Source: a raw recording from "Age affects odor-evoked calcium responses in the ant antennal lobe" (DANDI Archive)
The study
The authors image the antennal lobe of living clonal raider ants (Ooceraea biroi) and ask whether odour coding differs between young, nurse-like ants (about two weeks old) and older, forager-like ants (about two months old). Ants received general odorants, alarm pheromones or paraffin oil solvent.

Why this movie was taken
It is one of many recordings in that comparison, not chosen for what it shows. A 60-day-old worker (ant4) received 48% 3-hexanone, a general odorant, triggered from 2.4 to 7.4 s. GCaMP6s in Orco-positive olfactory sensory axons brightens when calcium rises. Right antennal lobe; up is lateral, right anterior, though the picture may be rotated or mirrored. Top row: mean of 4 planes 25-70 µm deep; bottom: 4 planes 85-130 µm deep; glomeruli elsewhere are missed. Left: fluorescence, contrast set separately per row. Right: change from the first 3 volumes (dark grey none, brighter a rise, black a fall). Two-photon, 40 volumes 1.21 s apart, 0 to 47.18 s; 0.385 µm pixels. Planes were aligned in x and y only, so depth shifts can cause flicker or light and dark mottling; bleaching is uncorrected.

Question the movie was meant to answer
Does calcium in the sensory axons change around the odour pulse, and if so where, when and for how long?

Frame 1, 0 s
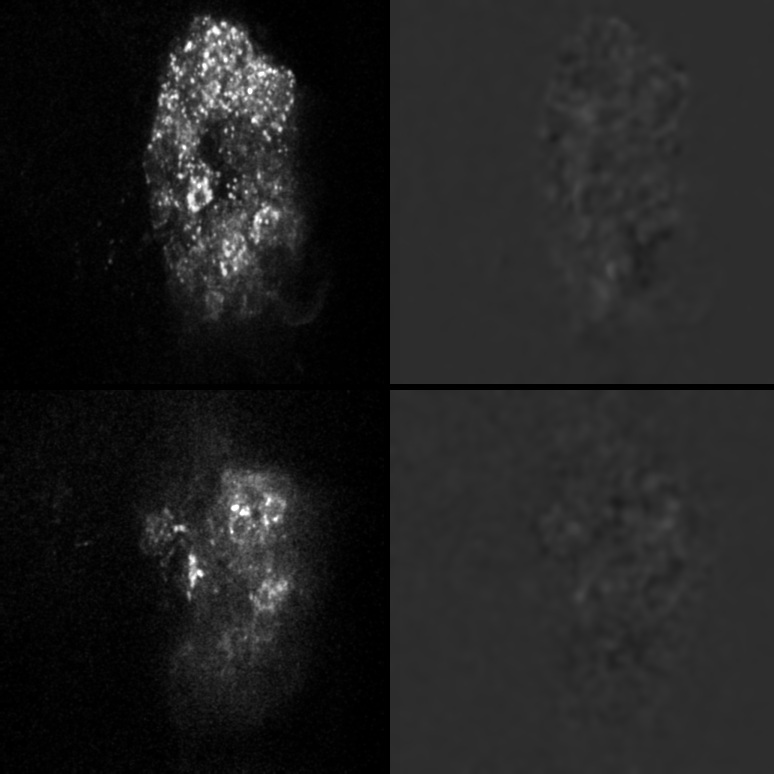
The Orco-positive sensory neurons of this forager-aged ant have their cell bodies in the antenna and send their axons into the antennal lobe, the first olfactory relay of the brain. Each neuron generally pairs Orco with one tuning odorant receptor, and axons sharing a receptor are thought to converge on the same glomerulus, where they synapse with projection neurons and local interneurons. When an odour opens these receptor channels, spikes reach the terminals and calcium enters through voltage-gated channels; GCaMP6s brightens, reporting presynaptic input rather than the lobe's output. The 3-hexanone pulse will test which glomeruli are recruited, and whether their calcium outlasts the odour.

For now the axons are at rest, before the odour. In the shallower planes, resting GCaMP fills a broad, densely speckled neuropil, the specks probably being terminals or axon branches, with a few ring-like patches that look like glomeruli with brighter rims. Deeper, signal concentrates in fewer patches and a short bright strand, perhaps an axon bundle. Brightness here mixes expression, resting calcium and depth, so brighter glomeruli are not necessarily more active. The change maps show only faint mottling, as expected of a volume that belongs to its own baseline, with no glomerulus standing out.

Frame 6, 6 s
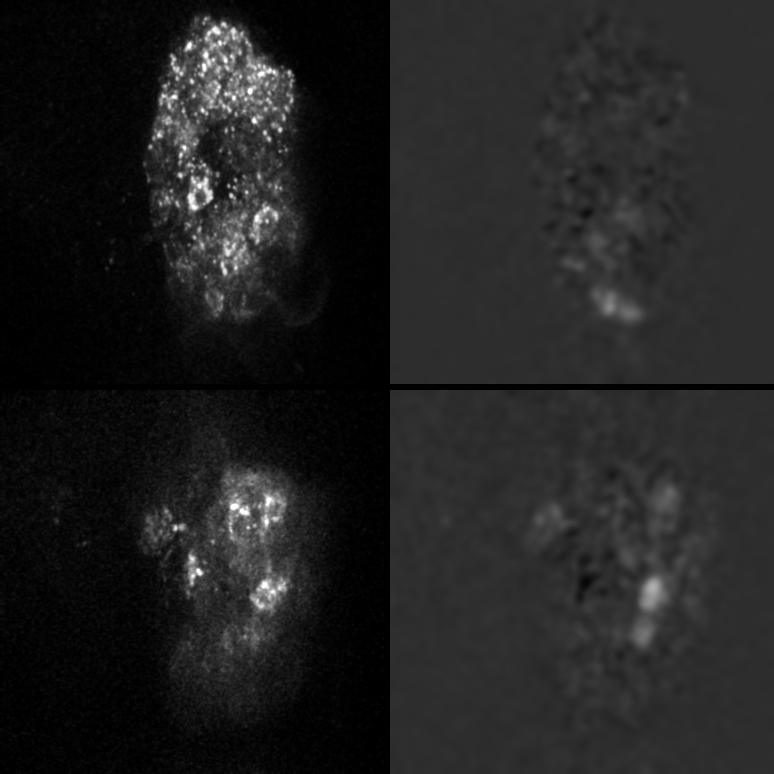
The clearest odour response so far is in a deep anterior glomerulus, whose sensory axons gain calcium abruptly at 6 s, within the pulse. Its fluorescence goes from baseline at 5 s to roughly half above it in one volume, with its medial neighbour and, more weakly, an anterolateral patch joining. This is what firing would produce if these receptors bind 3-hexanone, with each spike admitting calcium at the terminals. One volume alone could mislead, but in a second 3-hexanone trial in the same ant the same glomerulus starts to brighten in the same volume.

A deep posterior glomerulus is raised by only about 10% from 4 s to 6 s. It could be an early, weak input, but it does not brighten at this time in the second trial, so a small movement is at least as likely. The bright strand beside it dims slightly without changing place, through drift in depth or a fall in its own calcium.

Two adjoining patches at the medial edge of the shallower planes rise at 4 s, dip slightly below baseline at 5 s and rise again at 6 s. GCaMP6s usually decays too slowly for that, so a depth shift probably contributes. The densely speckled lateral neuropil shows no sustained rise, so any recruitment is sparse.

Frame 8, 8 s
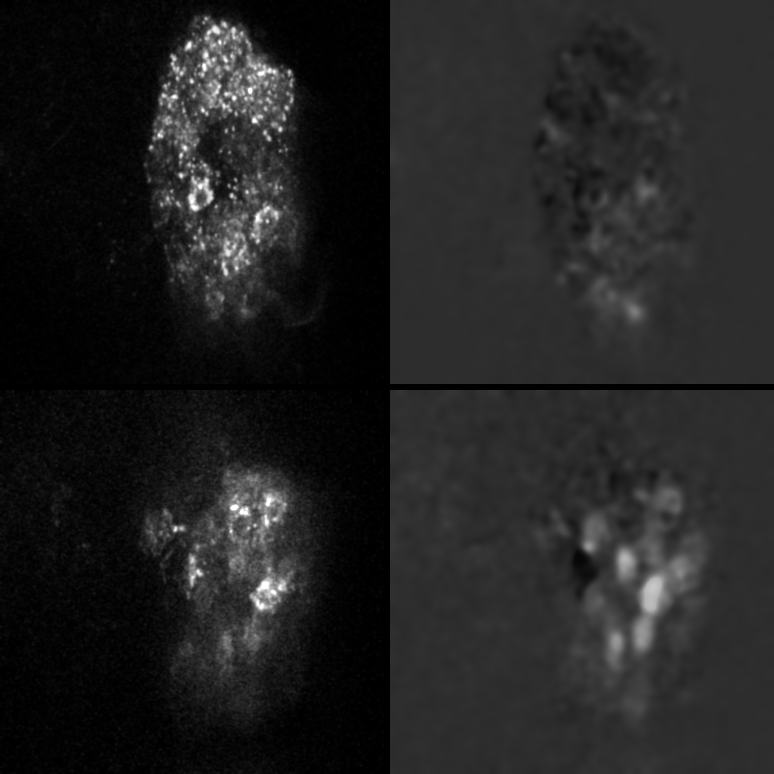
Several groups of sensory axons now carry the 3-hexanone response, and in most of them calcium is still rising about a second after the pulse ended. The deep anterior glomerulus strengthens through 7 and 8 s while its medial neighbour stays high, which makes the rise seen at 6 s look like real odour input. A central glomerulus and another near the medial side join at 7 s and are brighter at 8 s, and a weaker patch just lateral to the anterior glomerulus also rises. Their later rise could reflect receptors less sensitive to this ketone, needing odour to build up. Odour lingering at the antenna, continued firing and slow GCaMP6s decay could all prolong the signal.

The weak posterior rise fades through 7 s and is nearly back to baseline by 8 s, unlike the anterior-central group, which is much the stronger evidence. The bright strand keeps dimming where it lies, and a new patch brightens between it and the central glomerulus; drift in depth makes that patch less certain. The shallow lateral neuropil is slightly below baseline, which could be depth shift, bleaching or, less certainly, reduced axonal calcium.

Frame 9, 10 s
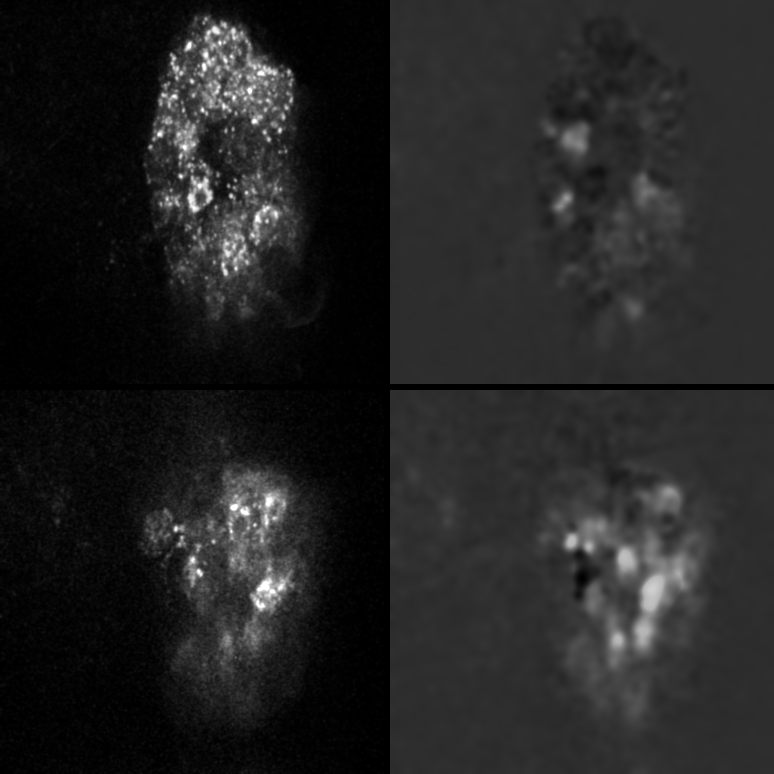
The response in the deep sensory axons reaches its height now, about two seconds after the pulse was switched off. The anterior glomerulus has roughly doubled its resting fluorescence, and its medial neighbour, the central, the near-medial and the anterolateral glomeruli are all brighter than at 8 s. Calcium still climbing after the pulse suggests that odour reaches the antenna late or lingers there, or that firing continues.

Two patches in the shallow posterior neuropil, beside and lateral to the bright-rimmed glomerulus, jump from baseline to nearly 40% above it within this one volume, their existing specks brightening in place. A bright spot next to the deep posterior glomerulus appears in the same volume. A depth shift could do this, but all three switch on in the same volume of a second 3-hexanone trial in this ant, and not in its alarm-pheromone trial. They are therefore more likely late-recruited or offset-responding axons, and the spot may be a fibre feeding them. In other insects some olfactory sensory neurons do fire to falling odour (in cockroach, PMC6208657). The broader shallow anterior rise is weak but was already starting at 8 s.

Of the shallow medial pair, one patch has returned to baseline and the other is fading, so sustained calcium is not shared by every glomerulus.

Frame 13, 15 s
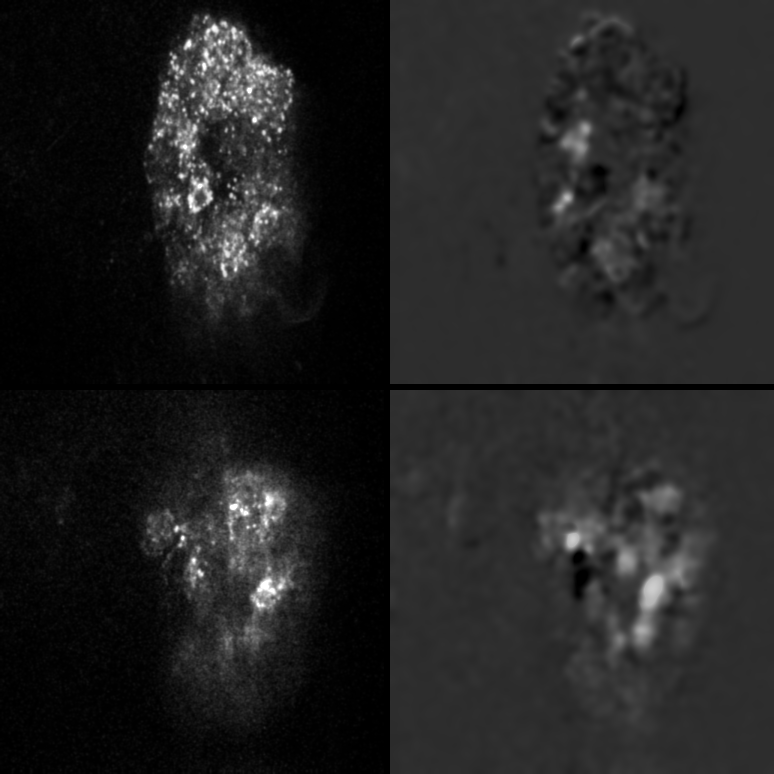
The sensory axons are now leaving the response at different rates. The deep anterior glomerulus still holds strong calcium about seven seconds after the pulse, longer than GCaMP6s decay would explain. Its axons may still be firing, to lingering odour or through prolonged receptor activity, but firing need not continue: in flies given intense odour, calcium in sensory terminals stays high well after their electrical response has ended (PMC4994068). Its medial neighbour falls only modestly. The central glomerulus fades clearly by 15 s and the one near the medial side has lost about half its rise. Having also joined late, they fit receptors less sensitive to 3-hexanone, which would drop out first as odour clears, though this remains a guess. The anterolateral glomerulus declines only slightly.

The two shallow posterior patches hold the level they reached at 10 s almost unchanged, so they were no one-volume flicker. Light and dark edges now outline the shallow neuropil, yet the patches keep their place and size, which favours sustained calcium over a shift. The bright spot near the posterior glomerulus holds in the same way and probably belongs with them. The shallow medial pair brightens again at 12 s and is largely gone by 13 s, more like movement than calcium.

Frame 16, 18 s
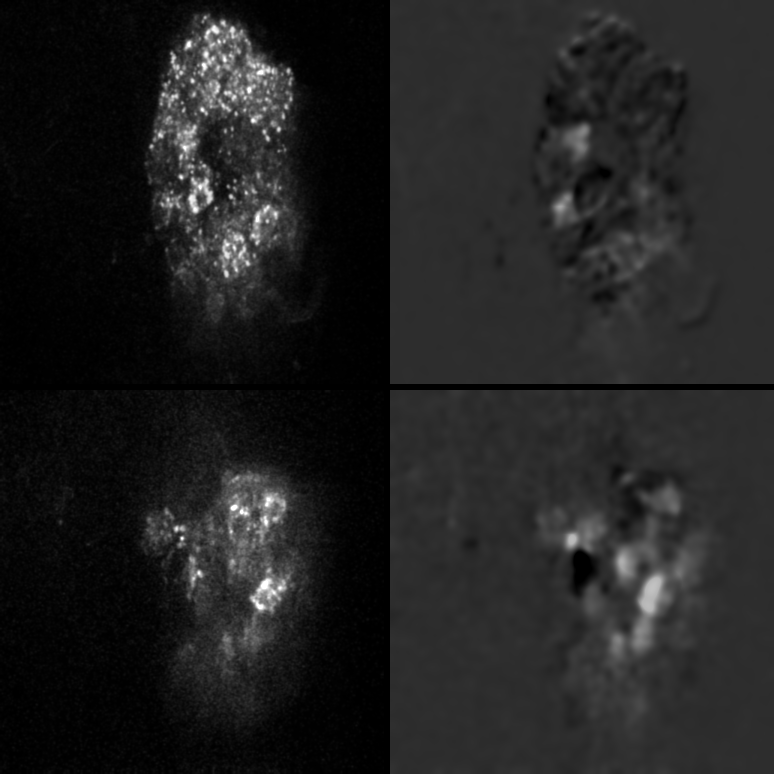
The deep sensory axons still hold part of their calcium response about ten seconds after the pulse, which GCaMP6s decay alone would not explain; continued firing and slow clearance of calcium built up in the terminals are both possible. The anterior glomerulus stays strongest and its medial neighbour eases a little further. The anterolateral glomerulus is still raised, while the weaker patch lateral to the anterior one fades by 18 s.

The central glomerulus does not keep falling after 15 s: it holds through 17 s and looks slightly larger and brighter at 18 s, so an early drop-out through low receptor sensitivity is now less supported there. The increase is no bigger than its usual change between volumes. It also coincides with probable tissue movement, as the change signal in the shallow medial neuropil breaks into light and dark specks and the dark area along the strand widens. A new burst of firing is therefore not needed to explain it.

The two shallow posterior patches persist through this shift, which strengthens the case for real calcium there.

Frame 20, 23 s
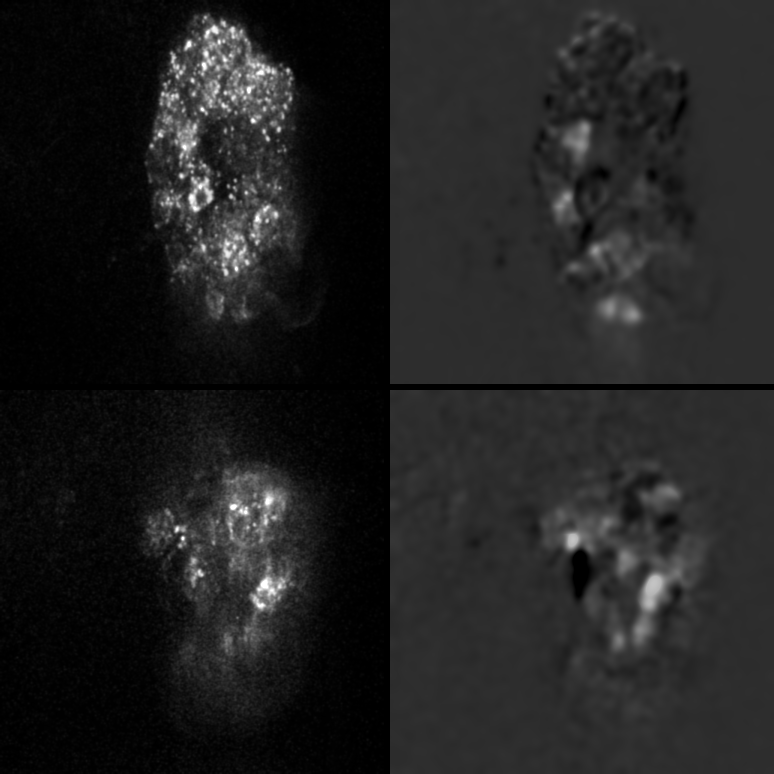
The strongest deep sensory axons are still shedding their calcium only slowly, about sixteen seconds after the pulse. The anterior glomerulus stays well above baseline and its medial neighbour holds a smaller rise; lingering odour or prolonged receptor activity could keep them firing, or calcium may simply be slow to clear from the terminals. The anterolateral glomerulus also remains raised. The central glomerulus weakens at 21 s, partly recovers at 22 s and is clearly fainter at 23 s; its enlargement at 18 s therefore did not lead to sustained new firing.

The shallow pair at the extreme medial edge brightens at 19 s, nearly vanishes at 21 s and returns at 23 s, when its two glomeruli also appear sharper in raw fluorescence. GCaMP6s should not clear that quickly, and new dark edges around the deep anterior glomeruli at 23 s point to a shift in depth, so this is not good evidence for renewed odour input.

The two shallow posterior patches change little through these shifts, as sustained calcium would, though a lasting displacement is not fully excluded.

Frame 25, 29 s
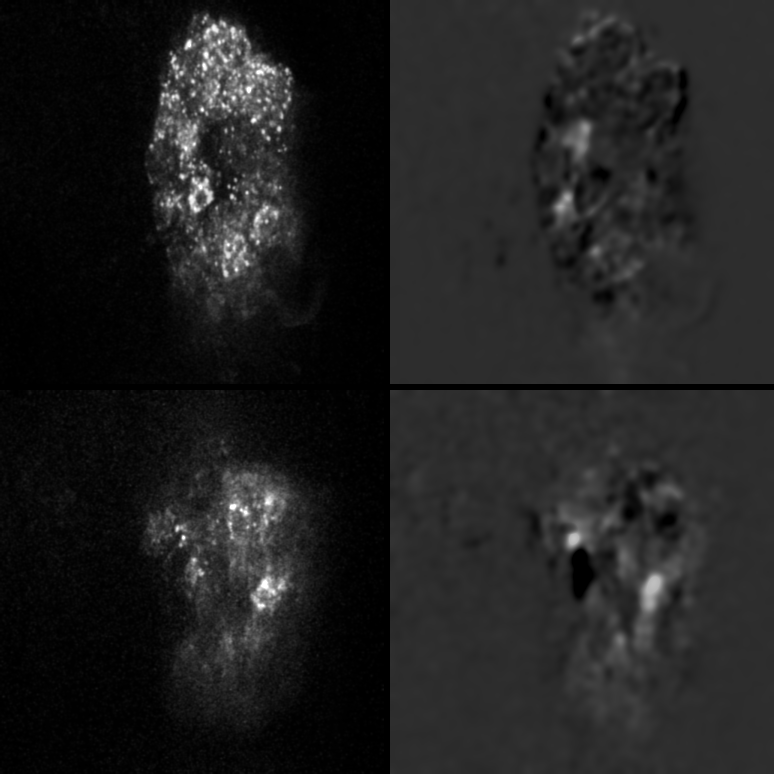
The deep anterior glomerulus keeps the clearest sustained signal about 22 seconds after the pulse. Its sensory axons lose only a little more calcium by 29 s, through continued firing or slow clearance, although a lasting shift could add to the apparent rise. Its medial neighbour stays weak, and the central glomerulus flickers at a low level, while the anterolateral signal fades and is broken up by dark patches, making its remaining calcium hard to judge. The two shallow posterior patches still persist with little decay.

The shallow medial pair disappears by 24 s, partly returns at 28 s and is gone again at 29 s, as its glomeruli blur in raw fluorescence. The adjoining shallow anterior rise largely flickers with it, so the broad rise I noted at 10 s is now weaker evidence of odour input. A faint glow in the deep medial tissue is stronger at 27 and 29 s than at 28 s, opposite to the shallow pair. Depth movement explains this better than alternating bursts of firing.

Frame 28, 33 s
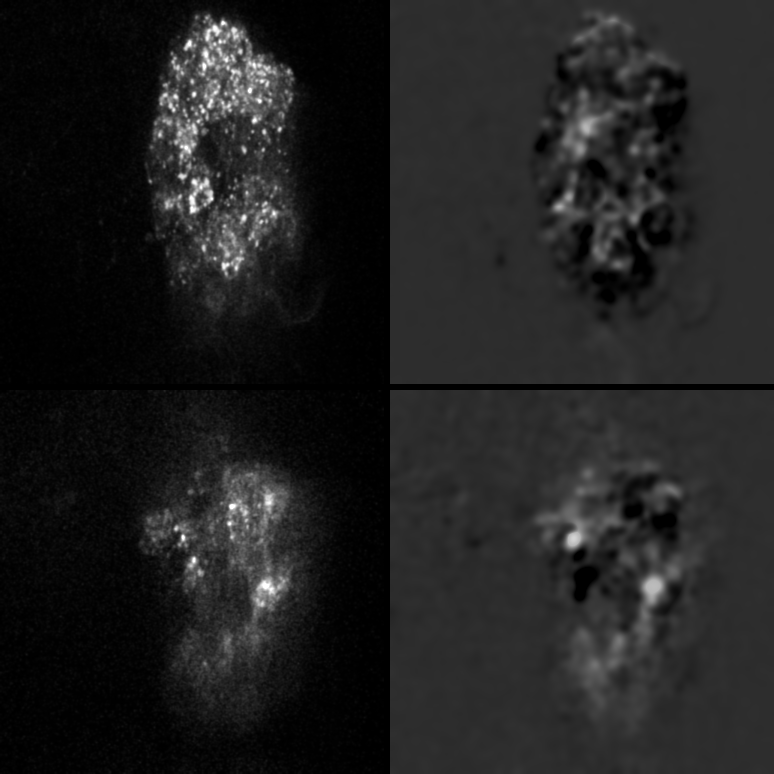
The deep anterior glomerulus still carries the clearest sign of sensory-axon calcium about 25 seconds after the pulse, although tissue movement now distorts its outline. Its signal shrinks from an elongated patch at 29 s to a compact spot at 33 s, but its average brightness barely changes, so the axons there have not clearly calmed. Its medial neighbour fades. The glow in the deep medial tissue grows and the dark strand breaks up at 33 s, which points to a change in depth.

The shallow neuropil becomes mottled at 30 s, eases slightly at 31 s and is most disrupted at 33 s. An anterior glomerulus loses its ring-like outline in raw fluorescence and leaves a dark hole in the change map; axons falling silent would dim it without rearranging its specks.

The two shallow posterior patches change outline under the same disturbance, one spreading and the other narrowing, yet both stay about a third above baseline. Their calcium therefore probably outlasts the movement.

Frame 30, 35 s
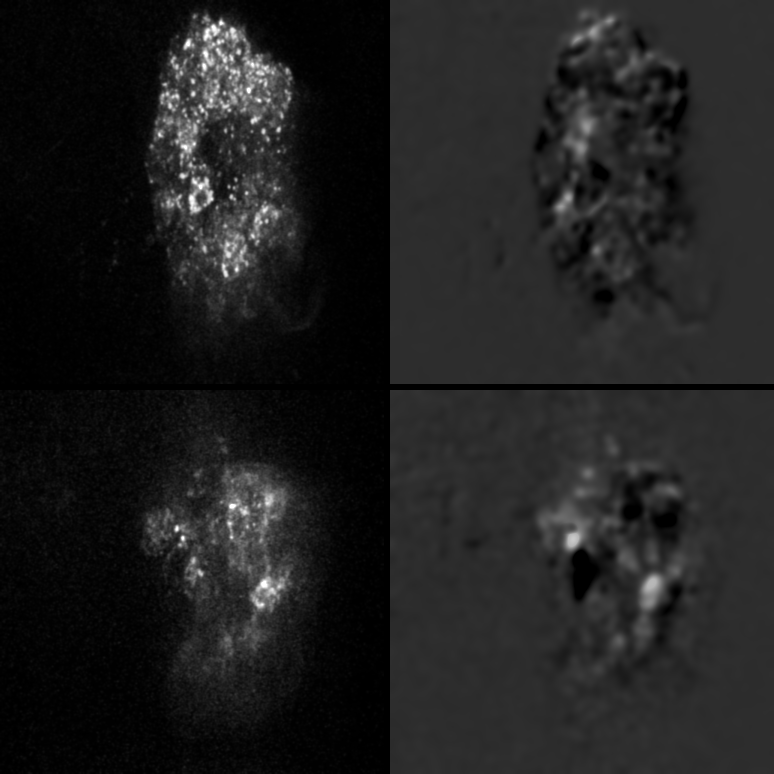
The deep anterior glomerulus loses sensory-axon calcium faster over these volumes, yet is still raised by about half about 28 seconds after the pulse. Its signal lengthens again at 34 s and keeps that shape at 35 s, with a fainter rise medial to it, so its shrinking at 33 s was a matter of depth; its average brightness nevertheless falls at both steps. Calming axons or clearing calcium would explain the fall, though the returning depth could contribute.

The lobe's tissue only begins to settle toward its earlier depth. The deep medial glow drops sharply at 34 s and is nearly gone by 35 s, while the dark strand rejoins into one patch. Over the same volumes the shallow anterior glomerulus partly regains its ring-like outline, though much mottling remains at 35 s. Such coordinated reversal across both depths fits movement, not several axon groups changing their firing together.

The two shallow posterior patches persist, the more lateral one weaker by 35 s.

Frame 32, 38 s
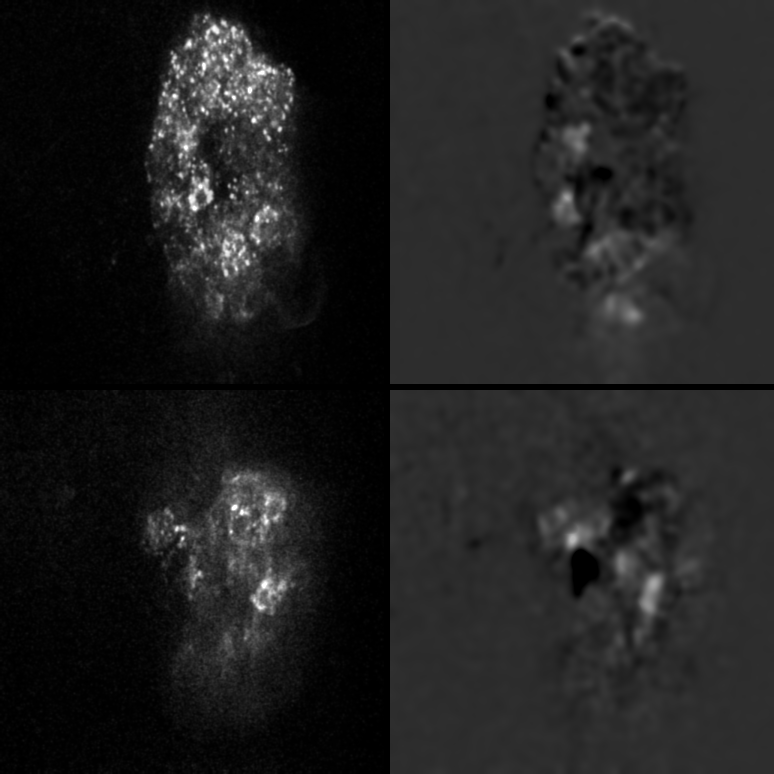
The shallow neuropil settles closer to its resting alignment, which gives a cleaner view of which sensory axons may still hold calcium about 30 seconds after the pulse. Its mottling fades through 36 and 38 s, yet the two shallow posterior patches remain, the more medial one becoming more compact and distinct. Outlasting the disturbance supports sustained calcium there.

In the deeper planes, the anterior glomerulus stays raised and elongated but keeps dimming, while the rise just medial to it fades. The central glomerulus stands out at 36 s and holds through 38 s, so a small residual response is possible. The posterior glomerulus remains slightly raised, as it has been for much of the recording, which could be weak sustained input or displacement.

The shallow medial pair goes from slightly below baseline at 35 s to clearly bright at 38 s, sharpening in raw fluorescence as the adjoining anterior rise returns. Movement probably drives this reappearance, though it could also be re-exposing axons whose calcium is still raised.

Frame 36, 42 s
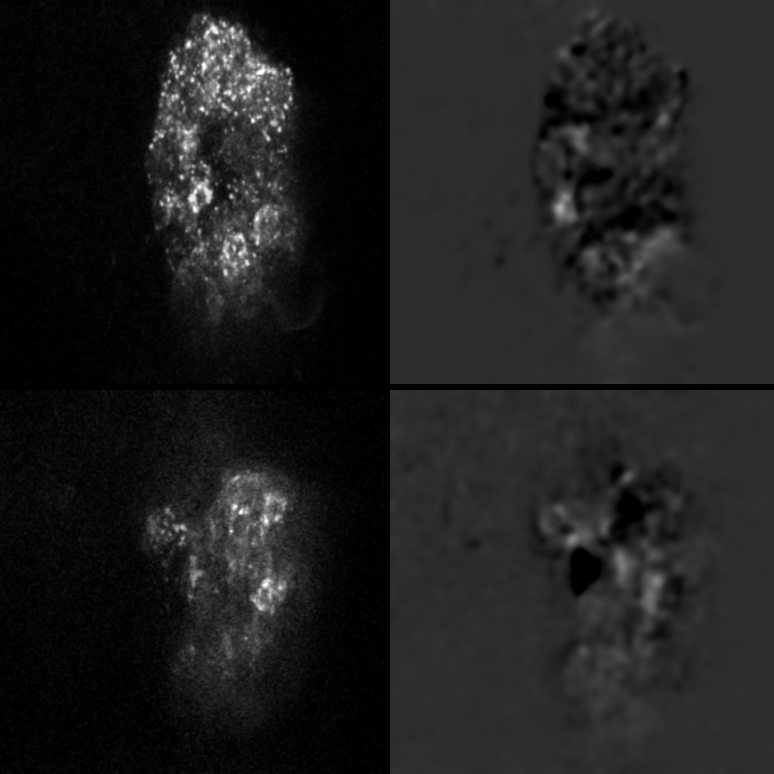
Tissue movement again masks the late calcium signal, so the settling I described at 38 s was brief. The shallow medial pair stays bright at 39 s, disappears at 40 s, partly returns at 41 s and is gone at 42 s. GCaMP6s should not clear that fast, and the deep medial glow rises at 42 s just as the pair vanishes, the same opposition seen at 27-29 s. The shallow neuropil's mottling also worsens at 40 s, eases at 41 s and returns at 42 s. The lobe is probably moving back and forth in depth, so the new bright patch beside a dark band at the shallow anterior edge need not mean axon firing.

The deep anterior glomerulus still appears raised about 35 seconds after the pulse, but its signal is dimmer and more broken by 42 s. Slowly declining calcium and displacement could both contribute. The central glomerulus keeps a weak rise. Of the two shallow posterior patches, the more medial remains compact and bright while the more lateral weakens, leaving sustained calcium in the first plausible but unproven.

